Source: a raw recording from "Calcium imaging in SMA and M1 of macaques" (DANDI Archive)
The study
The authors image calcium in projection neurons in deep layers of the supplementary motor area (SMA) and primary motor cortex (M1) of four rhesus macaques, at rest or during an arm-reaching task. They ask how activity differs between conditions and whether cells are active in synchrony or in repeating sequences.

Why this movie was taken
It is one of many recordings in that collection, from M1 of awake male macaque V, 4 years old, during a reaching session; reach times are not in the file. AAV-delivered GCaMP6f, mainly in projection neurons, brightens as calcium rises with firing. A head-mounted one-photon miniscope images through an implanted gradient-index lens. Left: raw fluorescence, mostly out-of-focus glow. Right: same field, band-passed dF/F above each pixel's 25th percentile in the clip, asinh scale 0 (black) to +1.8% (white); active neurons appear as bright spots, fine speckle is noise, and tissue movement can outline vessels or steady spots. The 29.8 s excerpt (150 frames, about 0.2 s apart, each averaging two raw frames) was placed around one randomly chosen event from the authors' event table. Pixels are binned 4x4; one dropped camera frame was replaced; motion and bleaching are uncorrected. Scale not recorded; the picture may be rotated or mirrored.

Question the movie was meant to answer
Which M1 neurons, if any, change calcium during this part of the task session, when, where, and together or separately?

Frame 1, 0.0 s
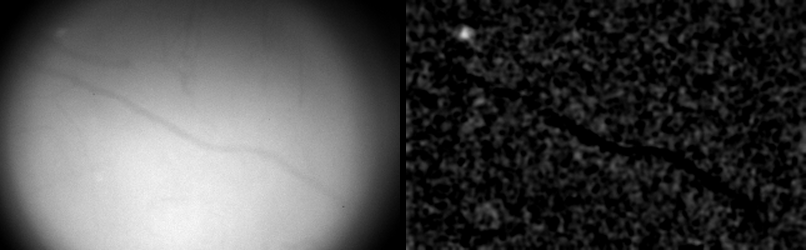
The tissue is deep-layer primary motor cortex of an awake macaque. Its projection neurons send motor commands toward the spinal cord and other brain targets, usually as brief changes in firing rate spread unevenly across the population around a reach. Each spike opens voltage-gated calcium channels. GCaMP6f binds the calcium that enters and brightens within tens to hundreds of milliseconds, then dims more slowly as the cell clears it, so a burst should appear as a fast rise and slower fall. The recording asks which cells do this, and whether they do it together.

At the start, one neuron already has raised calcium: a compact soma-sized spot near one end of the long blood vessel stands well above its own low level, and a faint spot marks it in the raw glow. It probably fired just before the clip began, so its onset is missed. A weak, diffuse patch across the vessel is only a possible second cell. The other neurons show no calcium rise above noise, though silent or weakly labelled cells would be invisible here. The vessel absorbs light through its haemoglobin; its darkness in the dF/F probably reflects a small tissue shift or blood-volume change, not neuronal inhibition.

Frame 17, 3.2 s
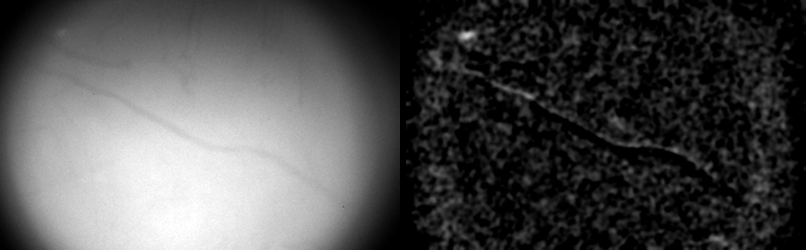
A second neuron probably fires briefly at 1.8 s, and by 3.0 s the whole field begins to brighten. The second neuron is a small spot across the long vessel from the first, close beside the vessel. It appears within one frame, at about 0.7% of local brightness, then drops to a weak remainder that seems to last past 2.5 s. A few spikes filling GCaMP6f quickly and clearing more slowly would do this, and the vessel, already shifting at 1.6 s, does not jump with it. Most of the evidence is one frame, so it remains a single, tentative event.

Between 2.8 and 3.2 s the diffuse glow rises by about 2%, and the brighter lens margin at 3.2 s is part of that rise. It could be summed calcium in labelled neurites and out-of-focus cells, but a change in illumination or depth is not excluded.

The cortex also shifts under the lens, giving the long vessel a bright rim beside its dark side and flattening the neuron near its end. That neuron loses contrast only slowly, without a fresh rise. Calcium slowly clearing or a small focus drift could explain this. A faint patch beside mid-vessel at 3.2 s is only a candidate.

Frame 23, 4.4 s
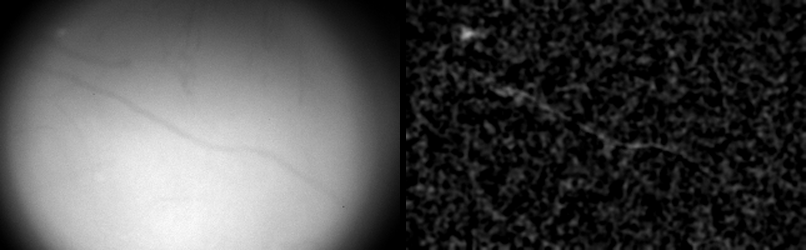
The field-wide glow that rose just before is now fading, and no single neuron shows a convincing calcium transient. The rise holds at about 2% at 3.4 s, halves by 3.8 s and is nearly gone by 4.4 s. A fast rise with a fall over about a second suits GCaMP6f reporting a brief burst across many labelled processes and out-of-focus cells. A change in illumination or tissue depth could share that shape. The lens-margin brightening fades on the same schedule, so it belongs to this rise.

The cortex also keeps shifting under the lens. The vessel's bright rim nearly vanishes at 3.4 s, returns strongly at 4.0 s and weakens by 4.2 s. Arm or head movement, pulse or breathing could drive this.

The neuron near the vessel's end brightens and flattens with the rim at 4.0 s, then dims within one frame. Allowing for the shift, its own fluorescence barely changes, so the flicker is mostly displacement. It stays above its later low level at 3.4 and 4.2 s, when most of the outline is gone, so some raised calcium remains plausible. The mid-vessel patch disappears by 3.4 s, which weakens its case as a cell.

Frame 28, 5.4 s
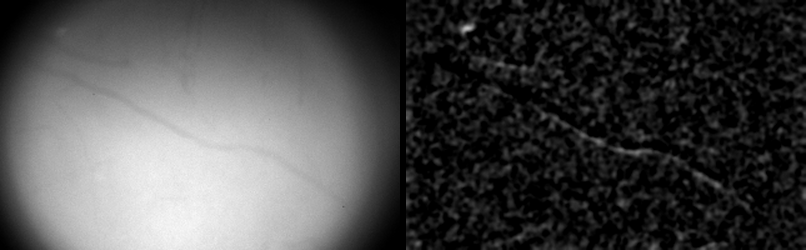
The same neuron near the vessel's end keeps its raised signal throughout, and no second neuron shows a convincing calcium transient. Its soma stays compact and bright at 5.0 s, when much of the vessel outline has faded, which adds modest support for sustained calcium elevation. Repeated spiking could maintain that level, but no fast rise and slower decay marks a discrete burst, and a steadily fluorescent cell displaced from its baseline position remains possible.

By 5.4 s the cortex has probably swung again under the lens. The vessel's bright rim strengthens on the side away from the neuron, with a dark band on the near side; the shorter neighbouring vessel gains a similar edge, and the neuron shifts slightly and flattens. That shared displacement fits tissue motion better than local dilation, so the neuron's sharper look here is not good evidence of new firing. Faint patches far from the vessel at 4.8 s are gone by 5.0 s and do not qualify as active cells.

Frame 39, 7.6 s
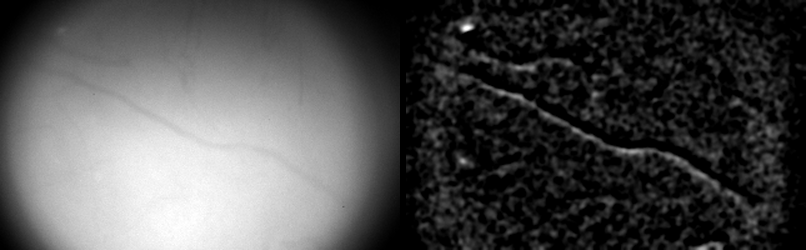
A neuron across the long vessel, well away from it, fires a brief burst, and the whole field brightens as it does so. Its spot starts to rise at 7.2 s, peaks at 7.4 s at about 1% of local brightness and has fallen to roughly 0.6% by 7.6 s. The peak comes one frame before the large swing of the vessels, while their outlines are still weak, so movement does not explain it. A short spike burst filling and then leaving GCaMP6f does.

The field-wide glow climbs from about 7.0 s and steps up to nearly 2% at 7.6 s, some 4.4 s after the previous rise, again with brightening at the lens margin. The burst leads this step slightly. Many labelled cells and processes may be firing around the same movement, but reach times are unknown and illumination or depth could also change the glow.

The neuron near the vessel's end weakens at 6.2 s, blurs at 7.2 s and looks very bright at 7.6 s as both vessels gain strong edges. Once the shift is allowed for, its fluorescence does not rise, so this is a steadily fluorescent soma being displaced. The patch at the lower edge arrives with the swing and is probably a moved structure.

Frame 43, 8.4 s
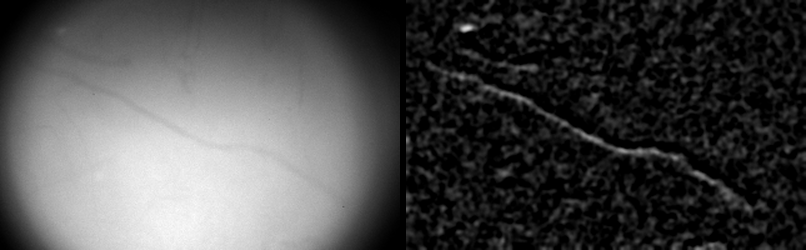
The burst in the neuron across the long vessel decays, and the field-wide glow fades with it. The neuron has dropped from its 7.4 s peak of about 1% to 0.3% at 7.8 to 8.0 s and reaches noise by about 8.4 s. This fast rise and fall over several hundred milliseconds fits GCaMP6f clearing after a few spikes. Most of the spot is hard to see by eye after 7.6 s because it sinks into the speckle. The glow across the whole field falls from nearly 2% at 7.8 s to its usual level by 8.4 s, and the lens margin dims with it.

The cortex does not return with them. Both vessels keep bright edges through 8.4 s, narrower than at 7.6 s, so the tissue stays displaced under the lens after the brightening is over. The glow is therefore not a simple readout of sideways position.

The neuron near the vessel's end stays bright and becomes flatter, but its own fluorescence is nearly constant after allowing for the shift, as a displaced, steadily fluorescent soma would be. The lower-edge patch persists too, which favours a moved structure over an active cell.

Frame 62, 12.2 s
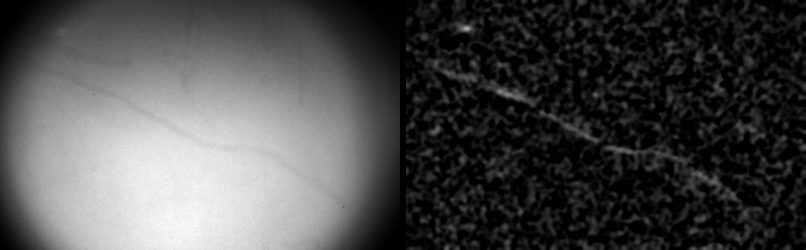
Two separate sources become active near the end of this stretch, and their signals overlap. Beside the far stretch of the long vessel, a neuron or small group brightens as a diffuse glow from about 11.2 s and is strongest at 11.8 to 12.0 s, at roughly 0.3% of local brightness. The vessel outline is faint then, so displacement does not explain it. A modest spike burst in a soma out of focus, or in several neighbours, would look like this.

The neuron across the vessel that fired at 7.4 s rises again at 12.0 s and is still raised at 12.2 s, at about 0.4%. It starts some 0.6 to 0.8 s after the diffuse source, so the two overlap without starting together. One overlap cannot show that they are linked. The field-wide glow rises only slightly, by under 1%, as they fire.

Meanwhile the cortex eases back from its displaced position. The neuron near the vessel's end looks dimmer at 11.6 and 12.2 s, but its own fluorescence holds steady once the shift is allowed for, so it has moved rather than lost calcium. The lower-edge patch remains while the displacement lasts and weakens as it eases, as a moved structure would.

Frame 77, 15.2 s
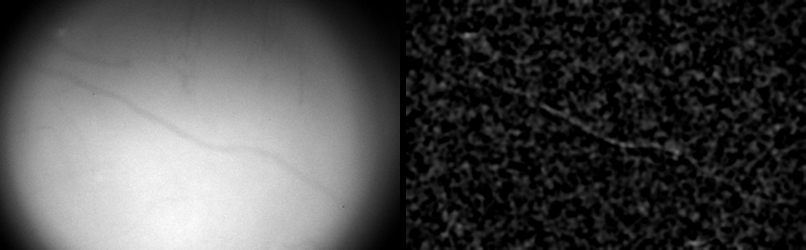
The two sources that were just active fall quiet, and no new calcium transient appears. The diffuse glow beside the far stretch of the long vessel is close to noise from 12.4 s and gone by 13.0 s. The neuron across the vessel is at most weakly raised until 12.6 s. Both have cleared within about a second of their peaks, as GCaMP6f would after modest firing.

The cortex settles nearer its baseline position under the lens. The long vessel's outline peaks again at 12.8 s, with the short vessel reappearing beside it, then both fade unevenly. The neuron near the vessel's end looks bright at 12.8 s, flattens by 13.6 s, and is faint by 15.2 s. After allowing for the shift, its fluorescence hardly changes across these frames. The apparent loss is therefore the local return of a steadily fluorescent soma, and falling calcium is not needed to explain it.

From 14.8 s the whole field brightens by about half a percent, which could be the start of another rise in background activity. A spot on the vessel's far bend at 15.2 s is too brief and too close to the moving outline to count as an active cell. The lower-edge patch still flickers faintly, as movement would make it.

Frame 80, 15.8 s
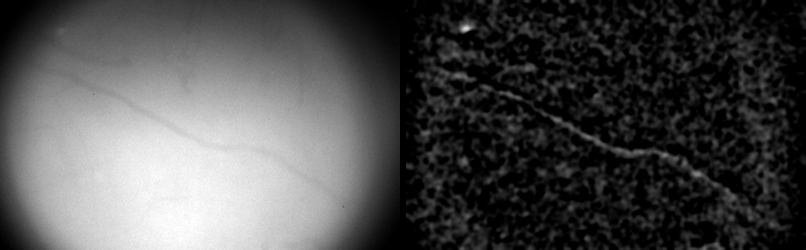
The neuron across the long vessel that fired near 7.4 s fires a clear burst again in the same place. Its spot rises at 15.4 s, peaks at 15.6 s at about 1% of local brightness and is down to roughly 0.6% by 15.8 s. The long vessel's outline has almost vanished at the peak and returns only as the spot fades, so displacement would predict the reverse. The size and shape nearly repeat the earlier burst, which strengthens the case for one cell firing a similar short burst twice.

The field-wide glow follows. It was already slightly raised, and it steps up to 1.7% at 15.8 s, with the lens margin brightening as part of it. As at 7.4 s, this neuron begins a few hundred milliseconds before the step. It may be active early in whatever movement or population event the glow reflects, although light or depth changes could alter the glow too.

The neuron near the vessel's end does the opposite to the eye: it blurs at 15.4 s, is lost at 15.6 s and is bright again at 15.8 s with both vessels. Its own fluorescence stays level when the shift is allowed for, so this is a steadily fluorescent soma being moved.

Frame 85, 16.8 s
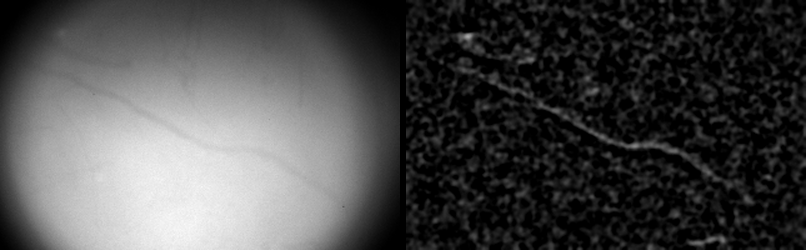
The field-wide glow peaks and collapses while the cortex makes two more swings, and no new neuron fires convincingly. The glow reaches 2.4% at 16.0 s, falls to 0.9% by 16.4 s and is at its usual level by 16.8 s. GCaMP6f in many labelled processes could fall this fast after brief shared activity, but a change in light or depth is not excluded. Both vessels sharpen at 16.0 s, fade by 16.2 s and return by 16.8 s with little margin glow, so displacement and brightening are separate things.

The neuron across the long vessel finishes its burst. About 0.4% remains at 16.0 s and it is within noise by 16.2 s, roughly 0.6 s after its peak. Decay over several frames is what a short spike burst should leave.

The neuron near the vessel's end is bright at 16.0 s, faint at 16.6 s and broader at 16.8 s as both vessels reappear. That again fits a steadily fluorescent soma being displaced. The lower-edge patch returns in the same swings, strengthening the case for a moved structure. A faint patch above mid-vessel at 16.8 s is too weak to count.

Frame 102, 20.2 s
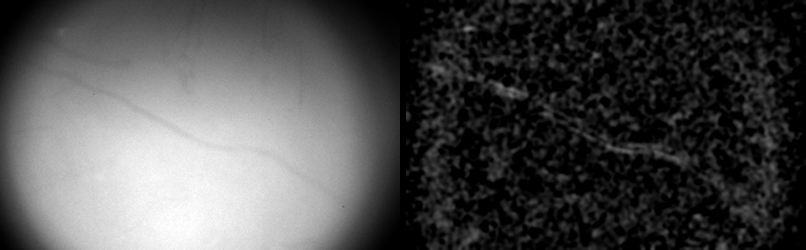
The labelled tissue is quiet for about three seconds, then the whole field brightens again. The field-wide glow sits below its usual level from 17.2 to 18.0 s, creeps up through 20.0 s and steps to 1.7% at 20.2 s, about 4.4 s after the last step. The glow on both sides of the lens margin is part of this rise. The cortex hardly moves sideways at that frame, so the rise is not simple displacement. Shared activity in labelled neurites and out-of-focus cells is a good candidate, with illumination or depth as alternatives. The neuron across the long vessel stays silent this time, so it does not fire with every rise.

By 18.0 s both vessel outlines and the neuron near the vessel's end are almost lost in the display, as a steadily fluorescent soma back at its baseline position would be. It reappears as a small spot at 18.4 s, but its own fluorescence does not change beyond noise, so no burst is needed.

At 20.2 s parts of the long vessel gain paired bright rims. A slightly narrower vessel or a small refocus could give these. The patch above mid-vessel returns faintly at 19.0 s but does not persist like an active cell.

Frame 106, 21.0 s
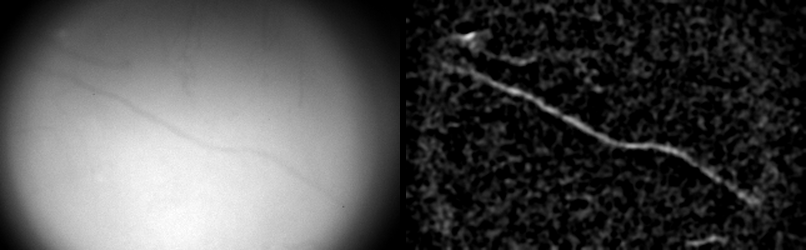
The field-wide glow peaks and fades, and the cortex swings sideways only afterwards. The glow reaches 2.4% at 20.4 s and is down to 1.0% by 21.0 s, while the large swing arrives at 21.0 s. In this cycle the brightening therefore comes first. That order would suit cortical activity leading a body movement that then jolts the brain, but no reach or body record is available, and a change in light could also brighten the field.

The long vessel's paired rims extend along much of its length at 20.4 s, merge by 20.6 to 20.8 s and sharpen into a narrow line at 21.0 s. The vessel's shadow is slightly narrower at 20.4 s, while the neuron near its end is no more blurred than before. A small change in vessel calibre is therefore as plausible as a change in focus, followed by lateral displacement.

That neuron is only a faint smear until 20.8 s, then becomes compact and bright at 21.0 s with the short vessel's outline. A spike burst could give so fast a rise, but a displaced, steadily fluorescent soma is likelier unless the signal outlasts the outlines. The lower-edge patch also returns from 20.6 s, again behaving like a moved structure.

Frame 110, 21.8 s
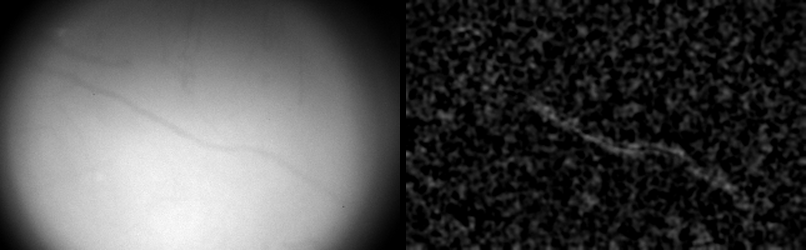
The cortex swings back, out and back again under the lens, and the neuron near the vessel's end fails the test I set for a spike burst: its brightness does not outlast the movement. It falls to a faint spot by 21.2 s and is lost at 21.4 s, then returns small and compact at 21.6 s together with the short vessel and the lower-edge patch. All three are gone by 21.8 s. In other GCaMP6f recordings a strong burst usually fades over several such frames, so a steadily fluorescent soma being displaced is the better reading, although a few spikes could be hidden in either peak.

The long vessel does not follow this fully. It stays blurred but visible at 21.4 s, and at 21.8 s only its middle and far stretch remain, faint and partly double-edged. Uneven tissue shift or a small focus change probably explains that, though a slight change in vessel calibre or blood volume could contribute. No second neuron shows a convincing transient.

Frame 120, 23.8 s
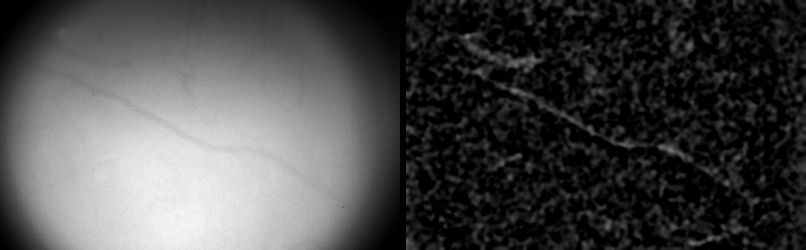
The cortex drifts close to its baseline position under the lens and then shifts out again, with no neuron producing a convincing calcium transient. From 22.2 to 22.8 s the long vessel shrinks to faint fragments and the neuron near its end cannot be told from noise. The long vessel sharpens briefly at 23.2 s and almost vanishes by 23.4 s. By 23.8 s it is a narrow line, and the short vessel is strongly outlined.

A small flat streak appears at 23.8 s, across the long vessel from the short one. It lies close to a steady spot in the raw glow, so it is more probably a displaced fluorescent soma or fine vessel than a new burst. The patch above mid-vessel shows at 23.2 s, lingers weakly at 23.4 s and is gone by 23.8 s. It lies near dark streaks in the raw image, so moved vessel edges explain it at least as well as firing. The lower-edge structure sharpens into a curved line at 23.8 s, which further weakens the idea that it is an active cell.

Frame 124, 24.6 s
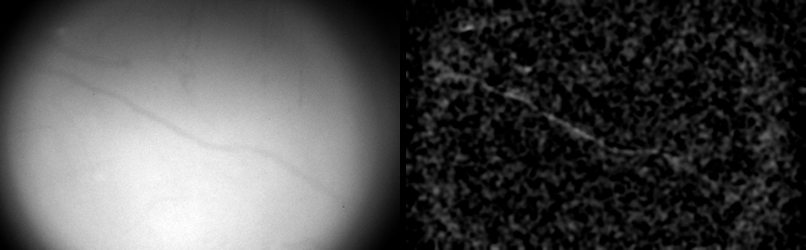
The whole field brightens again, while no single neuron shows a separable calcium transient. The glow steps from near its usual level at 24.2 s to 1.4% at 24.6 s, about 4.4 s after the previous step, and the lens-margin glow returns as part of it. Such regular steps would fit repeated task trials driving many labelled cells and processes. Reach times are unknown, and a repeating change in light or tissue depth could do the same. The neuron across the long vessel, which preceded two earlier rises, stays silent.

The cortex also swings back under the lens and out again. Both vessels fade to fragments at 24.0 s. The long vessel then sharpens along almost its whole length at 24.2 s and breaks up unevenly afterwards, so its segments are probably not moving equally.

The neuron near the vessel's end is a faint patch at 24.0 s, flat and brighter at 24.2 s, a weak streak at 24.4 s, and small and bright at 24.6 s. This is too rapid for one GCaMP6f rise and decay, and its own fluorescence is level once the shift is allowed for. A small spot at the short vessel's tip at 24.6 s sits against a dark dot, so it is probably a displaced vessel end. The flat streak from 23.8 s is already gone.

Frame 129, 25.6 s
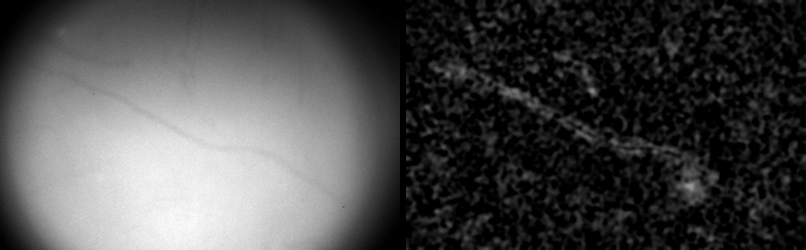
The neuron or small group beside the far stretch of the long vessel fires again, in the same place as near 11.8 s and already more strongly. Its diffuse glow is at most a trace at 25.2 s, clear at 25.4 s and brighter at 25.6 s, when it gains a compact core. A spike burst raising GCaMP6f over a few hundred milliseconds would do this. The broad halo probably comes from scattered light, a soma outside the focal plane, or labelled processes and neighbours.

The burst starts about 0.6 s after the field-wide glow stepped up, when that glow is already falling. It is therefore not just a bright patch of the general rise. The neuron across the long vessel stays silent, so the two sources that overlapped before do not fire together here.

This source does not follow the large sideways swing either. The neuron near the vessel's other end, both vessels and the lower-edge structure sharpen together at 25.2 s, and by 25.4 s the neuron is lost while the new glow rises. The long vessel has faint paired rims, so a small change in focus or vessel calibre could be present, but it would not easily explain so local a glow. The streak above mid-vessel at 25.6 s is more likely a shifted vessel edge.

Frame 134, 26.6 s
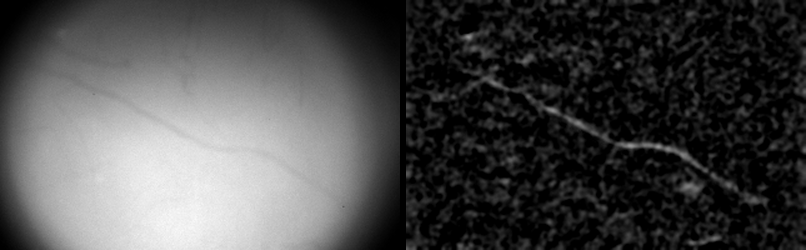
The neuron or small group beside the far stretch of the long vessel reaches the peak of its second burst, which is about twice as strong as its first. Its glow tops out near 0.6% of local brightness at 25.8 to 26.0 s, about half a second after it became visible, then holds near 0.4% from 26.2 to 26.6 s. A fast rise and a slower, graded fall fit a spike burst followed by calcium clearance and GCaMP6f decay. The shoulder may mean that some spikes continued after the peak. The halo shares this time course, so it is probably scattered light from the same source, though neighbours firing with it cannot be excluded.

Movement does not explain it: the long vessel's rims merge, blur at 26.2 s and then sharpen into a narrow line by 26.6 s while the glow keeps falling. The field-wide glow also drops to its usual level. The neuron near the vessel's other end stays unclear until 26.6 s, when it returns as a small spot with the lower-edge structure, as displacement predicts. The neuron across the long vessel, active with this source near 12 s, stays silent now, so their overlap is not fixed. Whether the burst relates to a reach is unknown.

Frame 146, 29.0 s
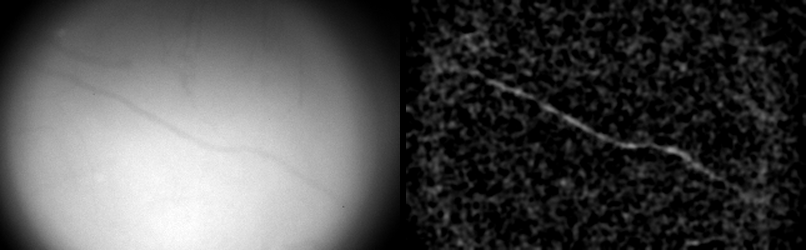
The burst beside the far stretch of the long vessel fades slowly. Its GCaMP6f signal is below half its peak by 26.8 s and about a third at 27.0 to 27.2 s, with the brightest core still visible as a small patch. A faint trace then seems to linger until about 28.6 s, more than two seconds after the peak. Slow clearance of a strong burst or a few later spikes could leave such a tail. It is only just above noise and the cortex is held displaced then, so it is tentative. The source is silent by about 29.0 s.

At 29.0 s the whole field brightens by 1.5%, about 4.4 s after the last step, and the haze around the lens margin is part of this rise. None of the local sources fires with it. Shared background activity could cause it, as could a change in light or depth.

The cortex holds its sideways displacement until this rise, then shifts. The neuron near the vessel's other end looks brighter from 27.4 to 28.6 s with the short vessel and lower-edge structure, and all three nearly vanish at 29.0 s. Its own fluorescence is level after allowing for the shift, so it is a steadily fluorescent soma being displaced.

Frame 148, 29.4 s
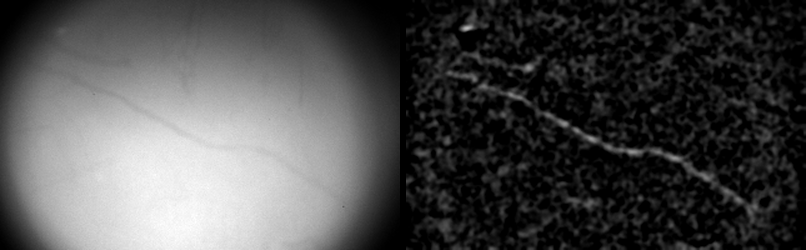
The field-wide glow begins to fade and the cortex swings sideways under the lens once more, with no local neuron firing a new calcium transient. The glow falls from 1.5% at 29.0 s to about 1% at 29.4 s, and the haze around the lens margin thins with it. The swing follows the brightening by about 0.4 s, similar to the order near 21 s. A movement driven by or accompanying cortical activity could produce that order, but nothing in the recording reports the animal's arm.

At 29.2 s the long vessel is blurred, with faint double edges. By 29.4 s it narrows and the short vessel reappears. In that same frame the neuron near the vessel's end returns as a small, flattened bright spot with a distinct dark patch on one side. A steadily fluorescent soma that has left its usual position would produce this pair, whereas a spike burst would brighten the soma in place. A few added spikes cannot be excluded.

The lower-edge structure does not return with the neuron, so this shift probably differs in direction or is uneven across the field. The source beside the far stretch of the long vessel and the neuron across the vessel both stay silent.

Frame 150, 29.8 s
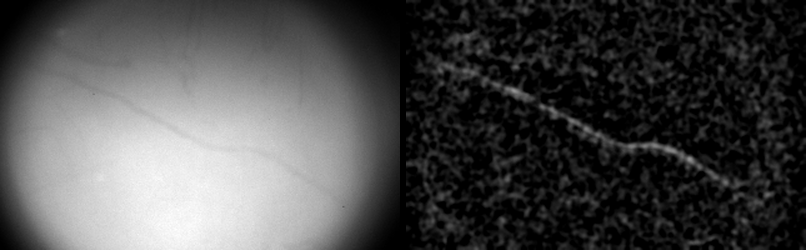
The clip ends with the cortex shifting back under the lens and no neuron showing a new calcium transient. The neuron near the vessel's end shrinks to a faint spot at 29.6 s and is lost in a weak smear by 29.8 s, as the short vessel fades too. Its own fluorescence shows no burst at any time once movement is allowed for, only a slow loss of contrast early on, so displacement of a steadily fluorescent soma explains the flicker. The field-wide glow is still about 0.8% above its usual level and falling.

Over the whole clip, three local sources were active. The neuron across the long vessel fired near 7.4 and 15.6 s, and more weakly at 12.0 s. The source beside the far stretch fired near 11.8 s and, more strongly, near 26 s. A spot close beside the vessel at 1.8 s is less certain. The two main sources overlapped once, near 12 s, and otherwise fired apart. The field as a whole brightened about every 4.3 s, possibly through shared activity too diffuse to resolve into cells. Weakly labelled, out-of-focus or motion-masked neurons could have been missed, and any link to reaching is untested.

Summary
Deep-layer M1 projection neurons fire in bursts that admit calcium, and GCaMP6f reports each burst as a fast brightening and slower fade. Here a few neurons did so briefly and mostly at different times. A neuron across the long vessel fired near 7.4 and 15.6 s, each about 1% of local brightness and back to noise within a second, and more weakly at 12.0 to 12.2 s. A neuron or small group beside the vessel's far stretch brightened from 11.2 to 12.2 s, then about twice as strongly from 25.2 s, peaking at 25.8 to 26.0 s and fading over one to three seconds. A spot close beside the vessel at 1.8 s is less certain.

The whole field also brightened by 1.4 to 2.4% at about 3.4, 7.6, 16.0, 20.4, 24.6 and 29.0 s, with a weak rise near 12 s: roughly every 4.3 s. Each rise was quick and mostly faded within one to two seconds. The cortex moved under the lens throughout, often around these rises. The neuron near the vessel's end flickered with that movement. Corrected for it, the neuron shows no burst, only a slow loss of contrast mainly in the first 8 s.

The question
Two sources clearly changed calcium and a third probably did, at the times above. They acted mainly apart. The two main sources overlapped once, near 12 s, starting 0.6 to 0.8 s apart, and each also fired without the other, so this clip does not show synchrony or a repeating sequence. The neuron across the vessel began a few hundred milliseconds before the field-wide steps at 7.6 and 15.8 s but stayed silent at the other large rises. If the field-wide rises are neural, many unresolved cells or processes were active together. Weakly labelled or motion-masked firing may be missed. Without reach times, no link to reaching can be tested.

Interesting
1. The field-wide rises could be shared activity at a trial-like rhythm. In mouse striatal interneurons, diffuse endoscopic glow reads out collective spiking [PMC6338468], and most imaged macaque premotor neurons were reach-related [PMC8329299]. Another reaching session from this animal shows similar rises, while two resting recordings from another animal's SMA show smaller ones. Illumination or depth changes could mimic this; confidence is moderate. Reach times and a calcium-insensitive channel would decide.

2. The burst near 26 s had a compact core and a broad halo with the same time course. This could be one soma blurred by scatter, or neighbours and dendrites active together. I favour one main source, with low confidence. Two-photon imaging, or source separation over many events, could distinguish them.

3. The neuron near the vessel's end is bright in the raw glow throughout, and its peak contrast falls by about a tenth in 8 s as its image broadens slightly. Falling calcium or slow focus drift could explain this. A calcium-insensitive co-label would separate them.

4. The long vessel sometimes gained paired rims (20.4 s), when its shadow was slightly narrower and the bright soma no more blurred. A change in calibre is as plausible as focus, with low confidence; vessel width measured alongside pulse, breathing and head motion would test it.

